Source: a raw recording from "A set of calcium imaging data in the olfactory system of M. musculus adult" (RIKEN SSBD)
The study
The authors use in vivo two-photon GCaMP imaging of the adult mouse olfactory system (sensory neuron cell bodies, their axon terminals in glomeruli, and mitral/tufted cells) to compare activity during nasal airflow and during odors at several dilutions.

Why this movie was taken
It is one odor trial of many in the collection, not chosen for what it shows. A living, tracheotomized mouse expresses GCaMP3 in mitral/tufted cells; the signal is probably from their dendrites in glomeruli (inferred). Odor: octylamine 1:100 (inferred from the file label), for 12 s; onset at about 55 s is only inferred, from signal timing in sampled trials of this series. Artificial sniffing, one cycle per 0.6 s (inferred). Both panels show the same 334 x 24 µm strip. Top: fluorescence, lightly smoothed. Bottom: dF/F against the mean of 48-53 s, 4 µm blur; black no change, red +30%, yellow +80%, white +150% or more, blue -25%, cyan -50%. Frames are 0.099 s apart, each the mean of 3 scans, covering 48.0-75.8 s of an 81 s recording. There is no motion or bleaching correction, and detector offset is not subtracted, so dF/F values are approximate.

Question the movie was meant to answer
Does mitral/tufted cell fluorescence in this strip change around the odor period or with the sniff cycle, and if so where, when and in which direction?

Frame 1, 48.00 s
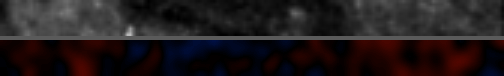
Mitral and tufted cells, the output neurons of the olfactory bulb, are idling here before the odor, under artificial sniffing alone. Each typically sends one apical dendrite into a single glomerulus, where axons of sensory neurons sharing one odorant receptor release glutamate onto its tuft. Periglomerular and short-axon cells can inhibit that tuft or the sensory terminals, so an odor may raise or lower output. GCaMP3 brightens when calcium enters through voltage-gated channels and NMDA receptors, and it decays over hundreds of milliseconds, which blunts modulation by a 0.6 s sniff.

Two brighter stretches of neuropil, each roughly 80-100 µm long, are probably dendritic tufts in two glomeruli; the dimmer tissue between them probably holds fewer labelled processes. The small bright spot beside the first stretch could be a dendrite or a tufted cell body.

Both presumed glomeruli sit patchily above their own 48-53 s mean, mostly by less than 30%, while parts of the gap sit slightly below. That could be airflow-driven or spontaneous activity, but one frame cannot separate it from photon noise or slight movement. Octylamine, expected near 55 s, will test whether either tuft is excited, suppressed or unaffected.

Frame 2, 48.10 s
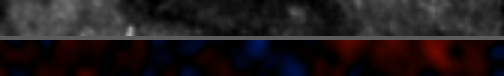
The mitral and tufted cells remain at rest, with no clear calcium event in either presumed glomerulus over this 0.1 s. The small patches above and below baseline have rearranged: one in the first glomerulus has largely faded, a neighbouring one has appeared in the second, and the deficits in the gap have moved. GCaMP3 usually takes hundreds of milliseconds to dim after calcium falls, so patches that vanish this fast are more likely photon noise or slight movement than individual dendrites switching off.

The second glomerulus does stay, as a whole, slightly above its 48-53 s mean in both frames, while the first has drifted closer to its own. A shared offset across a tuft could reflect weak airflow-driven or spontaneous input, or slow bleaching. Two frames cover only about a third of a sniff cycle, so they cannot show whether it follows the airflow.

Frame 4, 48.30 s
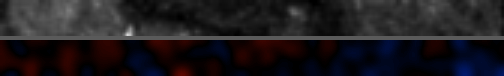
The mitral and tufted cells of the second presumed glomerulus lose their shared small excess here: the tuft is still mostly above its 48-53 s mean at 48.20 s, then mostly slightly below it at 48.30 s. The first stays patchily above its own, so the two no longer move together. The earlier suggestion of slow bleaching does not fit, because bleaching cannot take a tuft through its baseline within about 0.1 s.

A weak airflow-driven calcium signal subsiding late in a sniff could do this in one glomerulus only, since receptor types differ in their sensitivity to airflow. The drop is small and quick for GCaMP3, though, and the bright spot beside the first glomerulus changes shape slightly, so a small tissue shift, perhaps from heartbeat or tracheal breathing, could contribute along with photon noise. If airflow is the cause, the second tuft should rise again about every 0.6 s; half a cycle cannot show that.

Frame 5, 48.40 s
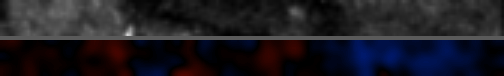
The mitral and tufted cells of the second presumed glomerulus keep losing calcium signal. Their tuft, mostly just below its 48-53 s mean at 48.30 s, is now below it almost throughout, by about 5% on average and nearly 10% in the deepest patches, and the last patch above the mean has gone. The first glomerulus stays patchily near or above its own mean.

A decline that continues in one direction and spreads across one tuft is harder to explain by photon noise than the earlier scattered patches. It fits calcium being cleared between airflow-driven bursts of receptor input. Because the reference mean averages over whole sniffs, a dip below it may be only the trough of a rhythm and need not mean inhibition, although periglomerular cells could deepen it.

The bright spot beside the first glomerulus barely changes, which makes a shift of the whole field less likely, but a local focus change remains possible. Airflow locking predicts recovery by about 48.6-48.8 s.

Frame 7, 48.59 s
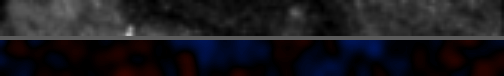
Calcium in the mitral and tufted cells of the second presumed glomerulus recovers from its dip. Their tuft is still mostly below its 48-53 s mean at 48.49 s, though less deeply. By 48.59 s the part far from the gap is at or slightly above the mean, while the edge facing the gap remains below it.

This return comes about when airflow locking predicted, and a new burst of receptor glutamate would probably raise dendritic calcium this way. The dip was therefore brief, which argues against sustained inhibition. The uneven recovery could mean that dendrites within the tuft differ in their drive, but differences this small may be noise.

The first glomerulus meanwhile settles closer to its mean, and parts of the gap drop below theirs. The gap is dim, so its dF/F is especially noisy. The bright spots hold their positions, yet a small focus change remains possible. One dip is not a rhythm: airflow locking predicts another low near 49.0 s.

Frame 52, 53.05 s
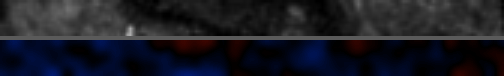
The mitral and tufted cells are still in their pre-odor state, with the same anatomy and no lasting calcium rise, but a rhythm near the sniff period is now clear. The second presumed glomerulus swings by about 4% to either side of its 48-53 s mean. Its lows at 48.40, 48.99, 49.58, 50.28, 50.97, 51.46, 51.96 and 52.65 s are 0.61 s apart on average, and its last two highs, at 52.35 and 52.95 s, are 0.6 s apart. That supports airflow locking. In other anesthetized mice, mitral and tufted cells also lock to the sniff without odor, and the two types prefer different phases [PMC7378796].

The bright spot within the gap swings by a similar amount at the same period, but it is highest roughly when the second tuft is lowest. A single brightness change of the whole field cannot do that, and the tuft shows no matching sideways shift. A sniff-timed change in focal depth, acting differently on the two structures, is not excluded.

The first glomerulus carries only a weak trace of the rhythm, about 1%, and slips to about 3-4% below its mean by 53.05 s, probably through bleaching, focus drift or slightly lower spontaneous activity. Odor-evoked responses will need to be larger or longer than these fluctuations.

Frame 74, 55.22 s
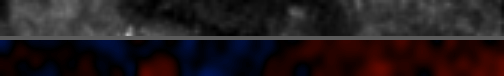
Mitral and tufted cells of the second presumed glomerulus show a tuft-wide signal rise close to the expected odor onset, but it belongs to their ongoing sniff-period swing and is not an octylamine response. The tuft was mostly above its 48-53 s mean at 54.73 s, slipped below by 54.93-55.02 s, was mixed at 55.12 s and is above it throughout by 55.22 s, by about 5% on average and up to 10% in patches. That is similar in size to its earlier highs.

Its recent lows, at 53.14, 53.84, 54.43 and 55.02 s, are about 0.6 s apart, so the rhythm keeps the sniff's pace. Airflow-timed receptor input or sniff-linked movement in depth could both drive it.

The bright spot in the gap, perhaps a dendrite or tufted cell, is about 5-6% above its mean at 55.02-55.12 s, around the tuft's low. This repeats the opposite timing it has shown since the start, so it needs no separate event. The first glomerulus only returns to around its mean. An odor response should outlast the tuft's next expected low, near 55.6 s.

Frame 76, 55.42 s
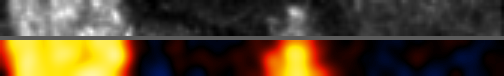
Mitral and tufted cells of the first presumed glomerulus now fire a strong calcium response, very probably to octylamine. Their tuft goes from around its 48-53 s mean to roughly +40% by 55.32 s and about +80-110% by 55.42 s. It brightens across its whole width and stops sharply at its border, as expected when one receptor type's axons release glutamate onto dendrites sharing that glomerulus. External tufted cell drive, glutamate spillover and gap junctions probably help recruit sister cells together.

The bright structure in the gap rises at the same time, over about 40 µm. It could be a small or grazed glomerulus, or a tufted cell with its dendrites; its timing suggests the same sniff delivered the drive.

The second glomerulus instead falls back to around its mean, so its 55.22 s rise was another turn of its sniff-period swing. Such selective near-doubling in its neighbours cannot be a shared focus shift. No clear suppression accompanies it yet.

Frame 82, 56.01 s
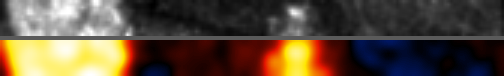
Mitral and tufted cells of the first glomerulus pass the peak of their first octylamine burst and partly relax. Their tuft reaches at least +150%, the top of the display scale, across most of its width by 55.62 s, eases to about +120% by 55.91 s, and is barely higher at 56.01 s. The rise takes about 0.3 s and the decline is slower and partial, as expected if a sniff's glutamate drives calcium entry and GCaMP3 then reports its clearance with a lag. One patch inside the tuft repeatedly rises less, so it probably holds fewer responsive dendrites.

The structure in the gap peaks in the same frame and relaxes with it, and its core is already climbing again at 56.01 s, from about +80% to +90%. That supports shared sniff timing and suggests the next burst is starting.

The second glomerulus lies about 3-6% below its mean from 55.52 to 55.82 s, touches it at 55.91 s, then dips again. It is still low when the first is high, as it was opposite to the gap structure before odor. Short-axon and periglomerular cells could also be inhibiting it, but its pre-odor dips were similarly deep, so suppression is unproven.

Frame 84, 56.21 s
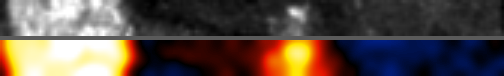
Mitral and tufted cells of the first glomerulus receive a second burst of drive before calcium from the first has cleared. Their tuft climbs from about +120% at 56.01 s to about +136% at 56.11 s and +139% at 56.21 s, reaching +150% in several large patches. This high comes about 0.6 s after the 55.62 s peak, as expected if the next sniff brings octylamine back to the receptors. Two bursts support sniff locking but do not prove it. The rise is small, probably because GCaMP3 is still bright from the first burst.

The gap structure takes part too: its core regains about +97% by 56.11 s, from +81% at 55.91 s, and is already falling at 56.21 s. It peaks about one frame before the tuft, so its cells probably receive their drive slightly earlier or clear calcium faster.

The second glomerulus sinks more uniformly below its mean, by about 4-6%. Apart from the brief return at 55.91 s, it has been low since 55.52 s, longer than its pre-odor dips. That makes weak inhibition through short-axon or periglomerular cells more plausible, though focus drift remains possible.

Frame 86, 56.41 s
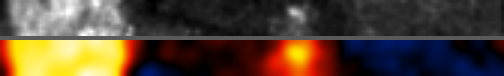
Mitral and tufted cells of the first glomerulus are clearing calcium after their second burst. Their tuft falls from about +139% at 56.21 s through an intermediate level to roughly +90-120% by 56.41 s, dimming across its whole width. It is now below the earlier trough near 55.91 s, so the second burst probably added less calcium than the first; receptor adaptation, presynaptic inhibition of the sensory terminals or periglomerular inhibition could each explain that. Extrusion and buffering then outpace entry between sniffs. Airflow locking predicts another rise near 56.6-56.7 s.

The gap structure declines too, from about +85% to +58% across its core, with its flanks dimming. Shared falling phases again suggest common sniff timing.

The second glomerulus stays mostly below its mean, by about 8% at 56.31 s and 5% at 56.41 s. The dip turns shallower as the first tuft relaxes, as its opposite rhythm would predict, so lateral inhibition remains possible but unproven.

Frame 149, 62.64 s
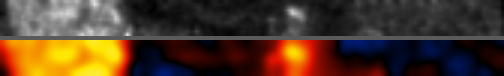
Mitral and tufted cells of the first glomerulus are still responding to octylamine about 7 s after the inferred onset, but in a weaker, adapted state with a strong sniff rhythm. Successive peaks fell from about +150% or more through +139%, +131% and +114% to about +98% by 58.0 s, and have since stayed near +90-110%. Adaptation was therefore largely over within about 2.5 s. Glomerular habituation to a longer, 30 s odor in other mice was traced mostly to the sensory neurons [PMC4585128]; presynaptic inhibition or transmitter depletion could add to it here. In this cycle the tuft swings from about +94% at 62.15-62.25 s to +60% at 62.44-62.54 s, then climbs again by 62.64 s. Eleven successive troughs since 56.51 s lie about 0.6 s apart, which makes sniff locking very likely.

The gap structure dims and recovers in step, its core going from about +60% to +38% and back to +54%.

The second glomerulus does roughly the opposite: it is lowest, about 5-6% below its mean, while the first peaks, and reaches its mean as the first dims. Because the same opposite swing existed before odor, it need not be odor-evoked inhibition. Averaged over whole sniffs, however, this tuft stayed about 4-5% low from 55.8 s to nearly 60 s and then about 2-3% low, a weak suppression that has eased.

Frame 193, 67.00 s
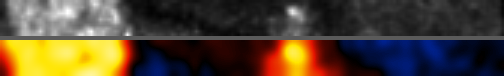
Mitral and tufted cells of the first glomerulus have held their adapted octylamine response for another 4 s, with no sign yet of odor offset, expected near 67 s. Their tuft falls from about +100% at 66.40 s to +66% at 66.70 s and regains about +91% by 67.00 s, much like the cycle near 62.4 s. Drive and calcium clearance have probably balanced, so adaptation after the early bursts has largely levelled off. The gap structure still keeps step, its core peaking at about +64% at 66.30 s and +73% at 67.00 s.

Peaks at 55.62, 62.15-62.25 and 66.40 s all fit one 0.6 s rhythm, strong support for sniff locking.

The second glomerulus again runs opposite, at or near its mean at 66.60-66.70 s and about 4-6% below it around the first's peaks. Its pre-odor lows at 48.40, 52.65 and 55.02 s fit the same rhythm. Because this swing precedes octylamine, airflow-timed input or sniff-linked tissue movement explains it better than odor-evoked lateral inhibition alone.

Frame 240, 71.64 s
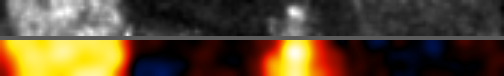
Mitral and tufted cells of the first glomerulus have passed from a sniff-by-sniff response into a nearly steady calcium plateau. Around 68 s the dips between sniffs filled in: troughs rose from about +66% to +95-105%, while peaks grew only from about +101% to +113%. The swing shrank from about 16% to 5% either side of the mean. From 71.05 to 71.64 s the tuft stays at about +90-100%.

The second glomerulus changed at nearly the same time. From about 67.2 s its sniff-averaged signal stepped from about 2% below its mean to 8-10% above, where it stayed until about 71 s. It keeps its 0.6 s swing of about 2% either side, now slipping from a high at 70.95 s to near its mean at 71.64 s. Such a continuing swing argues against the airflow having stopped, unless it is only movement.

A change in three structures about 12 s after the response began fits the end of octylamine delivery. Odor lingering in the nose could then drive receptor axons through the whole sniff cycle, and prolonged receptor or mitral cell firing could add to it. The plateau has lasted 3-4 s, too long for GCaMP3 decay alone. The second glomerulus could be rising through release from inhibition or weak odor drive of its own.

The gap structure has strengthened most, from about +55% on average to over +110% across its core, possibly through added recruitment. Its flank and the second glomerulus's edge look sharper, so a focus change may contribute.

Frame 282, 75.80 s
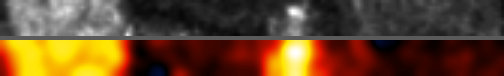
Mitral and tufted cells of the first glomerulus remain strongly excited more than 8 s after the expected octylamine offset, but their plateau is slowly sagging. Their tuft drops from about +95-105% at 71.64-71.74 s to roughly +77% by 75.80 s, dimming patchily and with no clear sniff-sized swing. Such slow decay fits tonic receptor drive fading as odor leaves the nose, or prolonged firing winding down, rather than GCaMP3 decay alone.

The gap structure does not follow: its core holds at about +100-125% on average, and about +140% at its brightest. Its cells probably form a separate unit with their own receptor input, although a focus change could sustain this difference.

The second glomerulus again lies mostly above its mean, by about 10% at 75.50-75.70 s, easing slightly by 75.80 s. Nearby dim tissue is also raised, by about 6%, so rebound from inhibition, focus drift and scattered light all remain possible. Its swing of about 2-3% still repeats every 0.6 s through this interval, with lows at 74.12, 74.71 and 75.31 s, so the airflow pulse probably persists. The first tuft's steadiness is then a change in its drive rather than loss of the sniff. Neither main tuft has settled at baseline.

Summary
Mitral and tufted cells receive sensory glutamate on dendritic tufts in glomeruli, and GCaMP3 reports the resulting calcium. Before odor (48-55 s), the second presumed glomerulus swung by about 4% either side of its mean every 0.60 s. A small structure in the gap, perhaps a grazed glomerulus or a tufted cell, swung similarly but in nearly opposite phase, and the first glomerulus showed only about 1%. From 55.32 s the first was strongly excited, very probably by octylamine, reaching at least +150% by 55.62 s. The gap structure rose with it.

The response pulsed every 0.6 s from its first burst. Peaks adapted to about +98% by 58 s, and dips deepened to about +60% (58-64 s), as each sniff renewed receptor drive and calcium partly cleared in between. Around 67-68 s the dips filled in and the tuft entered a plateau of about +100-114%, which sagged to about +77% by 75.80 s. The gap structure instead climbed from about +55% to +100-125%. The second glomerulus was weakly reduced early in the odor, averaging about 4-5% below its mean until nearly 60 s and 1-3% below after that. It stepped to about 8-10% above around 67-68 s and ended about 7-10% above.

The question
Largely answered for this trial. Fluorescence clearly changes around the odor period: the first glomerulus and gap structure increase from 55.32 s and remain raised at 75.80 s. Both follow the inferred sniff period, at about 0.60 s, from the first burst to about 68 s (about 20 cycles), with swings of about 16-20% and 12-16% either side of their means. The second glomerulus follows the same period before, during and after odor, roughly opposite in phase.

Three repeat trials of the same field show the same pattern: paired onset, adaptation, a small early dip in the second glomerulus, and the transition near 67-68 s. Each single dip of the second glomerulus is no deeper than its pre-odor dips; only its sniff average is lowered, so suppression is weak and movement could contribute. Without airflow and odor-valve records or a no-odor trial, neither the sniff phase nor octylamine as the cause is proven.

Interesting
1. *The rhythm gives way to a plateau near 68 s, close to the expected odor offset, while the second glomerulus keeps pulsing.* Airflow therefore probably continued, and lingering odor or prolonged firing may drive the first tuft through the whole cycle. Odor lingering in or before the nose has been suggested for responses just after odor in other mice [PMC6597857]. I am confident of the transition, not of its cause. Recording airflow and odor concentration while imaging receptor terminals would separate these.

2. *The gap structure recovers and strengthens while the first tuft sags.* Its core averaged about +55% at 60-66 s but +114% at the end, and the repeats do the same. Its cells may have separate receptor input or slower adaptation. Confidence is moderate, because focus could shift in the same way each trial. Z-stacks and a calcium-insensitive red marker would test it.

3. *The second glomerulus runs opposite to the first on a rhythm already present before odor.* No sideways tissue shift accompanies it, but movement in depth is not excluded. In other anesthetized mice, mitral and tufted cells lock to different sniff phases without odor [PMC7378796], so airflow-timed input or inhibition could do this. Confidence in the rhythm is high, in its cause low. Changing the sniff rate, adding a red reference and blocking GABA receptors locally would help.

